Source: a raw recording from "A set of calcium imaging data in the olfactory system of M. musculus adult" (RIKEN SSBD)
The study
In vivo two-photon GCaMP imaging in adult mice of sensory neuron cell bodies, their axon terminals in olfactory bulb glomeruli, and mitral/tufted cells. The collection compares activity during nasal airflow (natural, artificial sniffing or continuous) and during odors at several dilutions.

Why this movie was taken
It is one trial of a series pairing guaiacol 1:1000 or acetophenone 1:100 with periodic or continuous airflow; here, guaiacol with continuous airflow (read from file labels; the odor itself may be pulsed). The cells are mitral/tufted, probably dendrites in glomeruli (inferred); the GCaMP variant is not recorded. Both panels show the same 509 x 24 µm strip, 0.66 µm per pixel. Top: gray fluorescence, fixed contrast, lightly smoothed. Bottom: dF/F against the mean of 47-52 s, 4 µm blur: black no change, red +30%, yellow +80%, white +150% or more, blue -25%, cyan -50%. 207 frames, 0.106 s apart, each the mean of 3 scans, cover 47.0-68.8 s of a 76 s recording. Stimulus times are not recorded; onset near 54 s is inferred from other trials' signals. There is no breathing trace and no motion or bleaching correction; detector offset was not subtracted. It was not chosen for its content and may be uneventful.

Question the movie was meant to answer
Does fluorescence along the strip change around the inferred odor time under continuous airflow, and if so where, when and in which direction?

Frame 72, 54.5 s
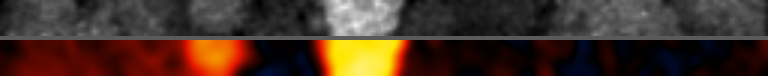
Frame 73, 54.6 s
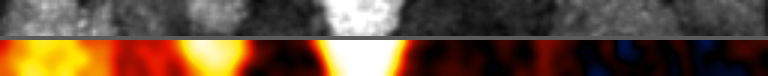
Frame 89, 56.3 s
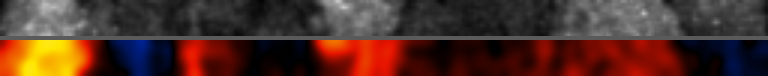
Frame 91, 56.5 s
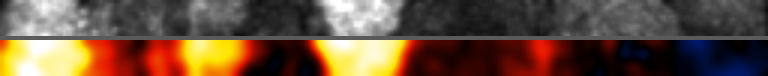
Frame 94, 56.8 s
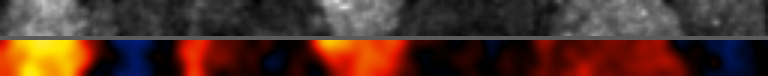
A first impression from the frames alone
The broadest patch dips at each bout on a slowly rising level. Frames: it stays near its mean at onset, then is raised in troughs (56.3, 56.9, 58.1, 59.4, 59.9, 60.4 s) and lower at peaks (56.5, 59.6, 60.1 s), with trough levels climbing to about 30%. The two components have different speeds, so two processes are probable. Inference: phasic inhibition or a small pulse-locked loss of airflow drive, plus a slowly growing tonic drive or disinhibition. Notes report that this patch follows the air cycle in periodic trials and is strongly excited by acetophenone, so a flow change with each odor pulse is a real alternative to circuit inhibition.

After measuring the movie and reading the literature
One glomerulus dips while its neighbors fire
In two trials of one odor in steady air, one spot in a mouse's smell center brightened overall but dimmed at most of its neighbors' bursts, perhaps because the odor both held it back briefly and slowly excited it; the cause is untested.

The cause of this effect cannot be tested here: there is no blank pulse, flow trace or receptor block. What can be counted is the pattern. In this strip of olfactory bulb, guaiacol in continuous air drives three glomeruli in ten bouts, 0.6 s apart. The broadest patch is dimmer at the bout than between bouts in 8 of 10 bouts here and 8 of 10 in the one other such trial. The failures are bouts 1 and 2 in both. In periodic air it is 0 of 10, and with acetophenone 0 of 30.

The patch oscillates with amplitude 0.155±0.012, against about 0.03 outside the odor, 205 degrees from the left responder. It first falls to about 0.79 of baseline, so the first reader's 'near its mean at onset' is wrong. Minima then rise to about 1.1 and peaks to about 1.5, mostly within four bouts, and the raised level outlasts the bouts by seconds. The display floor inflates these figures. Sideways shift correlates with the patch, but removing it leaves the amplitude unchanged. Light from bright neighbors would have the opposite sign.

Under periodic air the patch follows airflow before odor (0.343 at 58 degrees). Guaiacol cuts this to 0.155 and delays it to 107 degrees. Adding the continuous-air oscillation predicts 0.23 at 80 degrees: right direction, wrong size. The raised level afterwards appears in all three guaiacol trials. Acetophenone strongly excites the patch in three of three trials.

I favor synaptic suppression plus slow excitation, at only about 40%. Delayed excitation is a serious rival, since the oscillation is unclear at bouts 1 and 2 and grows later; against it, the first change is a fall. A drop in airflow with each pulse is another. A region with the same airflow amplitude and phase brightens at the bouts, but guaiacol may excite it, which would hide a flow loss. Direct inhibition of sensory neurons also fits. Whether fast and slow parts are two circuits or one biphasic response cannot be told.

Both ingredients are known. The nearest paper opened shows suppressed mitral/tufted glomeruli turning to a slow tonic rise under glutamate receptor block. Inhalation-locked dips are reported in single cells, and suppression usually mirrors reduced glutamate input, which speaks against purely lateral inhibition. What is left is seeing both parts together, bout by bout, in presumably one glomerulus of one mouse. The source paper was not reachable, and the label Fig8-S8 suggests it plots this series. Blank pulses through the same valve, with a flow sensor, would test the airflow rival.

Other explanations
1. Odor pulse reduces airflow drive (~20%). For: P4 follows airflow strongly (0.34); weak bout-locked signals in P5 and x 420-520 have roughly compatible phases. Against: region M (x 120-175) shares P4's air amplitude and phase (0.323 at 52 vs 0.343 at 58 deg) but goes the other way under guaiacol (0.28 at 341 deg), as does x 250-310. Guaiacol excitation there could hide a flow loss, so not excluded.
2. Delayed excitation (~20%): each bout evokes a peak ~0.34 s later and these accumulate. For: fits the rise, the antiphase, and oscillation that is unclear at bouts 1-2 and grows later. Against: the first change is a fall, to 0.79 and 0.77.
3. Guaiacol directly inhibits sensory neurons feeding P4 (~15%). Fits odor specificity; does not itself explain the rise.
4. Motion, focus, bleed, display (<5%): shift correlates with P4 (0.42, 0.51) but regressing it out changes nothing; template correlation falls slightly, 0.957 to 0.920, during odor.
Slow rise alone: disinhibition, tonic glutamatergic drive or the late phase of a biphasic response are not separable.

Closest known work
Nearest, PMC8578712 (opened at passages): two-photon GCaMP of mitral/tufted tufts in glomeruli; suppressed responses are lost under APV+NBQX and replaced by a slow tonic increase, while GABA-B block spares suppression. Same: suppression and a slow rise. Differs: separated by drugs; here both are visible together.
PMC6597857 (opened at passages): inhalation-linked dips in 9% of mitral and 2% of superficial tufted cell-odor pairs, also with clean air. Same: phasic dips. Differs: single cells, 0.25 Hz; no slow rise in the passages read.
PMC8059884 (opened at passages): suppressive calcium responses nearly always matched reduced glutamate input; tonic and biphasic patterns. Argues against purely lateral inhibition.
PMC11908152 (opened at passages): suppression grows with excitation in other glomeruli; no bout timing in the passages.
PMC3610170 (opened at passages): sniff-locked signals; no antiphase case in the passages.
PMC7335155 (abstract only): antagonism in sensory neurons; general support for rival 3.
Left as new: only the joint, bout-by-bout display in one glomerulus.

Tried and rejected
Could processing make it? The movie averages 3 scans, smooths lightly, sets a floor and a gamma, and excerpts 47-68.8 s. At 5.7 frames per cycle a 1.67 Hz rhythm is adequately sampled; averaging blurs depth and timing but cannot invert one patch alone. The floor inflates percentages; gamma does not create the dips. The level after 68.8 s is cut off.
Rejected: bleed (wrong sign), rigid motion (regressed out), saturation, chance rhythm. A shared flow change is inconsistent in M and x 250-310, inconclusive in weak regions, so only weakened.
Dip depth correlates with responder swing across bouts (0.39 and 0.62; 0.73 and 0.83 without bout 1), but sampling phase alone can produce this, so it is not used as evidence. R-minus-B color values in the acetophenone movies are unusable because the color scale runs to yellow there. The first fit used slightly wrong frequencies and was replaced. Lag below a frame was not resolved.

